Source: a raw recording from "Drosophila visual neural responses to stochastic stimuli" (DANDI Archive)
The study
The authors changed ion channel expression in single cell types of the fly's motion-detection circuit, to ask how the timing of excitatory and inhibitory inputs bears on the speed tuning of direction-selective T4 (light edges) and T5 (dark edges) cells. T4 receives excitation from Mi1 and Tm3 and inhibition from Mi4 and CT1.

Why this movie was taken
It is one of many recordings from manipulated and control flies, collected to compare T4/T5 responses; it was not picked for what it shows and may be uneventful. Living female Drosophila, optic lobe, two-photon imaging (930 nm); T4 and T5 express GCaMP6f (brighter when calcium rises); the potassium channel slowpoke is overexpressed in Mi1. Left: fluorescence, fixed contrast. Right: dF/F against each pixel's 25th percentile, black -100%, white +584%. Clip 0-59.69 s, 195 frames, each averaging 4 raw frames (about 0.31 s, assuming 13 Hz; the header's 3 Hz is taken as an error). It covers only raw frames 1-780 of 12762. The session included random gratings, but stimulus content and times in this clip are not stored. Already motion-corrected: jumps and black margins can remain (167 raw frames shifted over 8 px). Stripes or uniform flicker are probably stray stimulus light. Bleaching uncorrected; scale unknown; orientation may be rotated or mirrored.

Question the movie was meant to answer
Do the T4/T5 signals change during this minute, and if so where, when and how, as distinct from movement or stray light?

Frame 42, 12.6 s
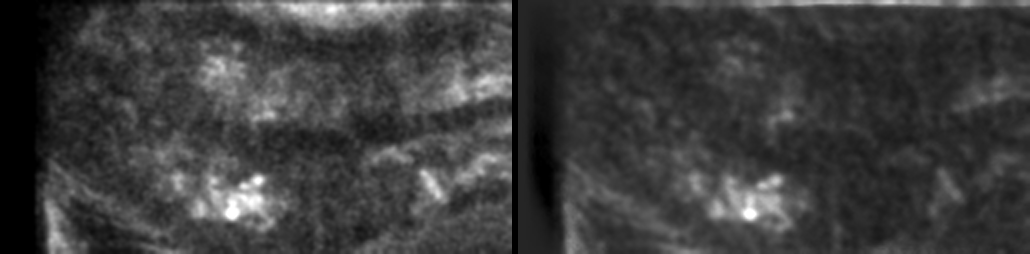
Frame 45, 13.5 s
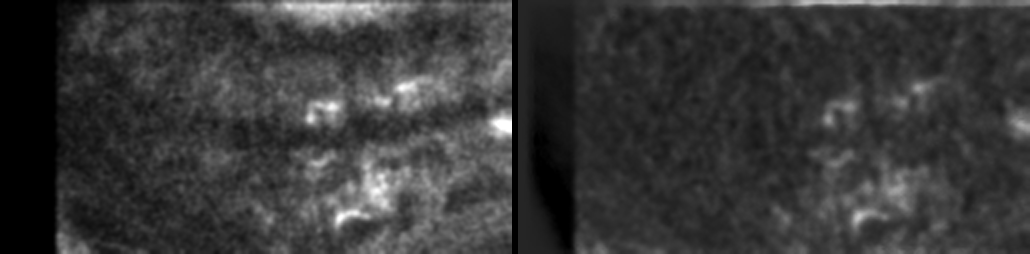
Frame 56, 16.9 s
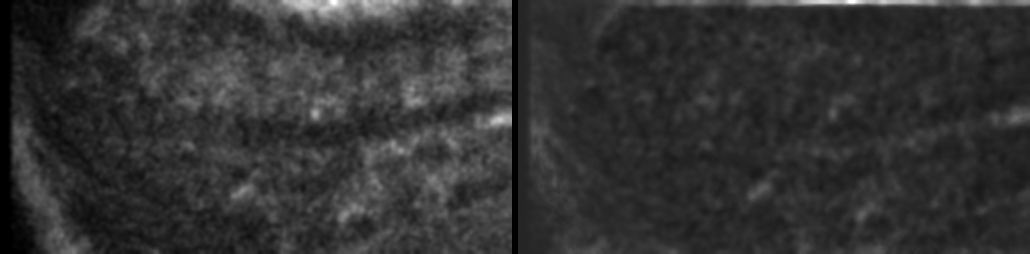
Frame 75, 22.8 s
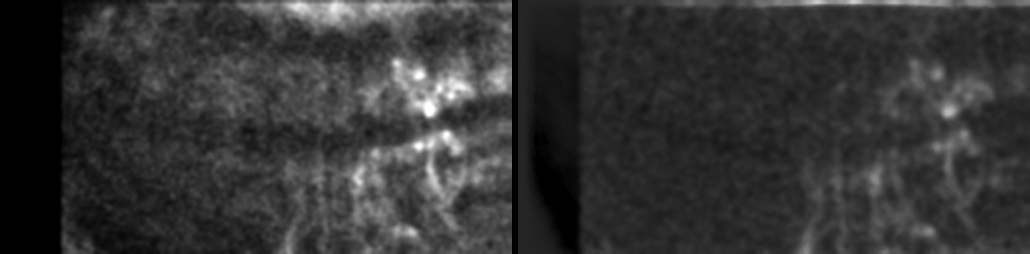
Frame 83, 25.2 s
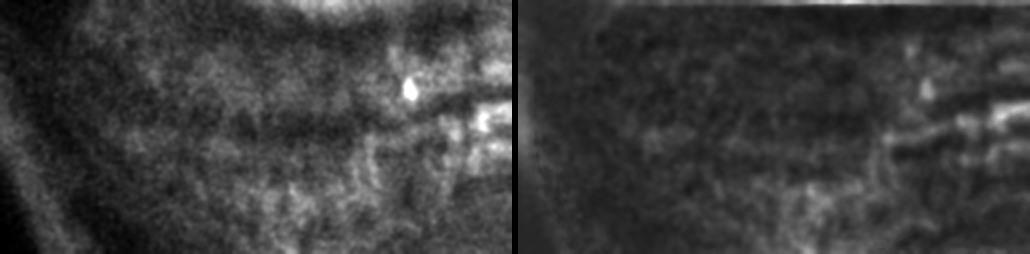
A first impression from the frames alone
Waves in opposite directions use different strips below the seam. Seen: the waves toward the far edge (about 12-14 s and 24-26 s) lit mainly a deep strip (12.6, 13.5, 25.5 s). The waves toward the side (33.5-35.7 s and 45.8-47.7 s) kept closer to the seam (beads at 33.8 s). The seam stayed nearly in place. Known: the lobula plate sorts T4/T5 terminals into layers by preferred direction. Inference: the strips are layers with opposite preferences, giving a functional layer map from untimed data. Only two waves per direction were recorded, and above the seam no split was clear.

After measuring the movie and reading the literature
Opposite sweeps light two neighbouring strips in flies
When activity sweeps across this part of a fly's visual system in one direction it mainly lights a deeper strip, and when it sweeps the other way it mainly lights a strip about 20 pixels shallower, as expected from the known sorting of motion-sensing nerve endings into layers by direction.

Three things could not be tested: the stimulus is not stored, no anatomical stack identifies the layers, and only the first minute of the session is available, so later waves could not be checked. Within those limits the first reader's observation holds.

T4 and T5 cells report motion direction, and their endings in the lobula plate are layered by it: front-to-back in the most frontal layer, back-to-front in the next, then up and down (PMC5582866). In this movie four waves cross the field, two left to right and then two right to left. Left-to-right waves peak 31 and 33 px below the dark seam, right-to-left waves 12 and 16 px. The shallow strip is sharply selective (dF/F 0.00 and 0.14 against 0.85 and 0.81). The deep one is not (0.84 and 0.53 against 0.34 and 0.53), so the strips are lit mainly, not exclusively, by one direction. Image shift does not explain this: the main ratios are nearly unchanged with no registration or without the worst frame.

The stronger evidence is from other flies. All six have waves at nearly the same times, which points to a shared stimulus schedule. With the third wave used as reference and left out, 16 of 16 usable waves in six flies have the expected strip bias. That count needs care. Column ranges were chosen after viewing the direction maps; with one fixed range it is 15 of 16 with a tie, and without registration 15 of 16 with one reversal in a shaky fly. Three of the 16 lie within the range of quiet windows. Within-fly cross-validation was clean in three flies, mixed in one, and not informative in two. Pixelwise reproducibility failed in those last two.

The best explanation, about 90% likely, is that the strips are adjacent lobula plate layers with opposite horizontal preferences. Naming the deep strip layer 1 and the shallow one layer 2 is inference from fibres that enter on the deep side. Axons crossing layer 1 could explain the weak deep selectivity, untested. The main remaining rival is that order or contrast polarity goes with direction, since left-to-right waves always came first here. Slowpoke in Mi1 is not required, because both driver controls show the pattern.

The source paper could not be read. Direction-specific layers of T4/T5 terminals are already in print, with maps described in captions. The result is ordinary; its use is to label layers in recordings without a stimulus log.

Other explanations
1. Residual shift, focus change or the registration itself: main ratios are the same without registration and without frame 86; three flies with median vertical shift 0 show the same strips. About 1%.
2. Stray light or movement: would not give strip-specific waves of opposite direction. About 1%.
3. Spontaneous waves: matched times in six flies argue against it. Below 1%.
4. Strips differ by something that goes with wave direction in this minute, such as contrast polarity (T4 versus T5) or order: both left-to-right waves came first and both right-to-left waves later in all six flies, so order and direction are confounded, and polarity is not recorded. About 6%.
5. Slowpoke in Mi1: the pattern is in both driver controls (2 of 2), so it is not needed. Below 1%.

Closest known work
PMC5582866 (opened at passages), nearest: text gives the preferred direction of layers 1-4; Figure 4 caption describes a per-pixel direction map from grating motion with nearly identical preferred directions within each layer, and selectivity of about 0.8 with ON and OFF edges. Same: opposite directions in adjacent layers in T4/T5 calcium. Differs: known stimuli, four directions, much stronger test. Left as new: only that the strips can be seen without a stimulus record and at matched times across six flies of this dandiset.
PMC5047565 (opened at passages): T4/T5 terminals active in specific sublayers for the four cardinal directions (Fig 1C caption).
PMC6797552 (opened at passages): chiasm and fibre routes, anatomy only.
PMC10522332 (opened at passages): T4/T5 typed by edge responses.
PMC8769539 (found, not opened): T4/T5 population encodes six optic-flow types.
Maisak et al. 2013, the original source, cited in PMC5582866; not opened.

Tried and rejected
A check failed (missing values spread through a running filter); its numbers are discarded. A check returned nothing and was rerun as a check. Ridge fits over all rows were contaminated by stationary bright patches; speeds there are not used. Pixelwise reproducibility correlations: main 0.26 and 0.31 against control -0.05, but in rec_15983242 0.22 and -0.06 against 0.25, and in rec_15982946 -0.02 and -0.12 against 0.11, so these two shaky flies fail that test; Mi1 control 0.55 and 0.29 against 0.34; CT1 control 0.47 and 0.41 against -0.01; RNAi 0.22 and 0.05 against 0.12. Mapping presumed vertical-motion responses between waves gave no clean layer 3/4 map; one such interval in the RNAi fly had a shallow bias of 1.88.
Raw-data handling: frames average 4 raw frames (0.31 s), which blurs wave timing but cannot move signal between strips in a direction-dependent way. Display gamma and clipping change amplitudes, so dF/F is not calibrated; clipped pixels were 0.09% or fewer. The excerpt limits the count to two waves per direction per fly and leaves order confounded with direction.

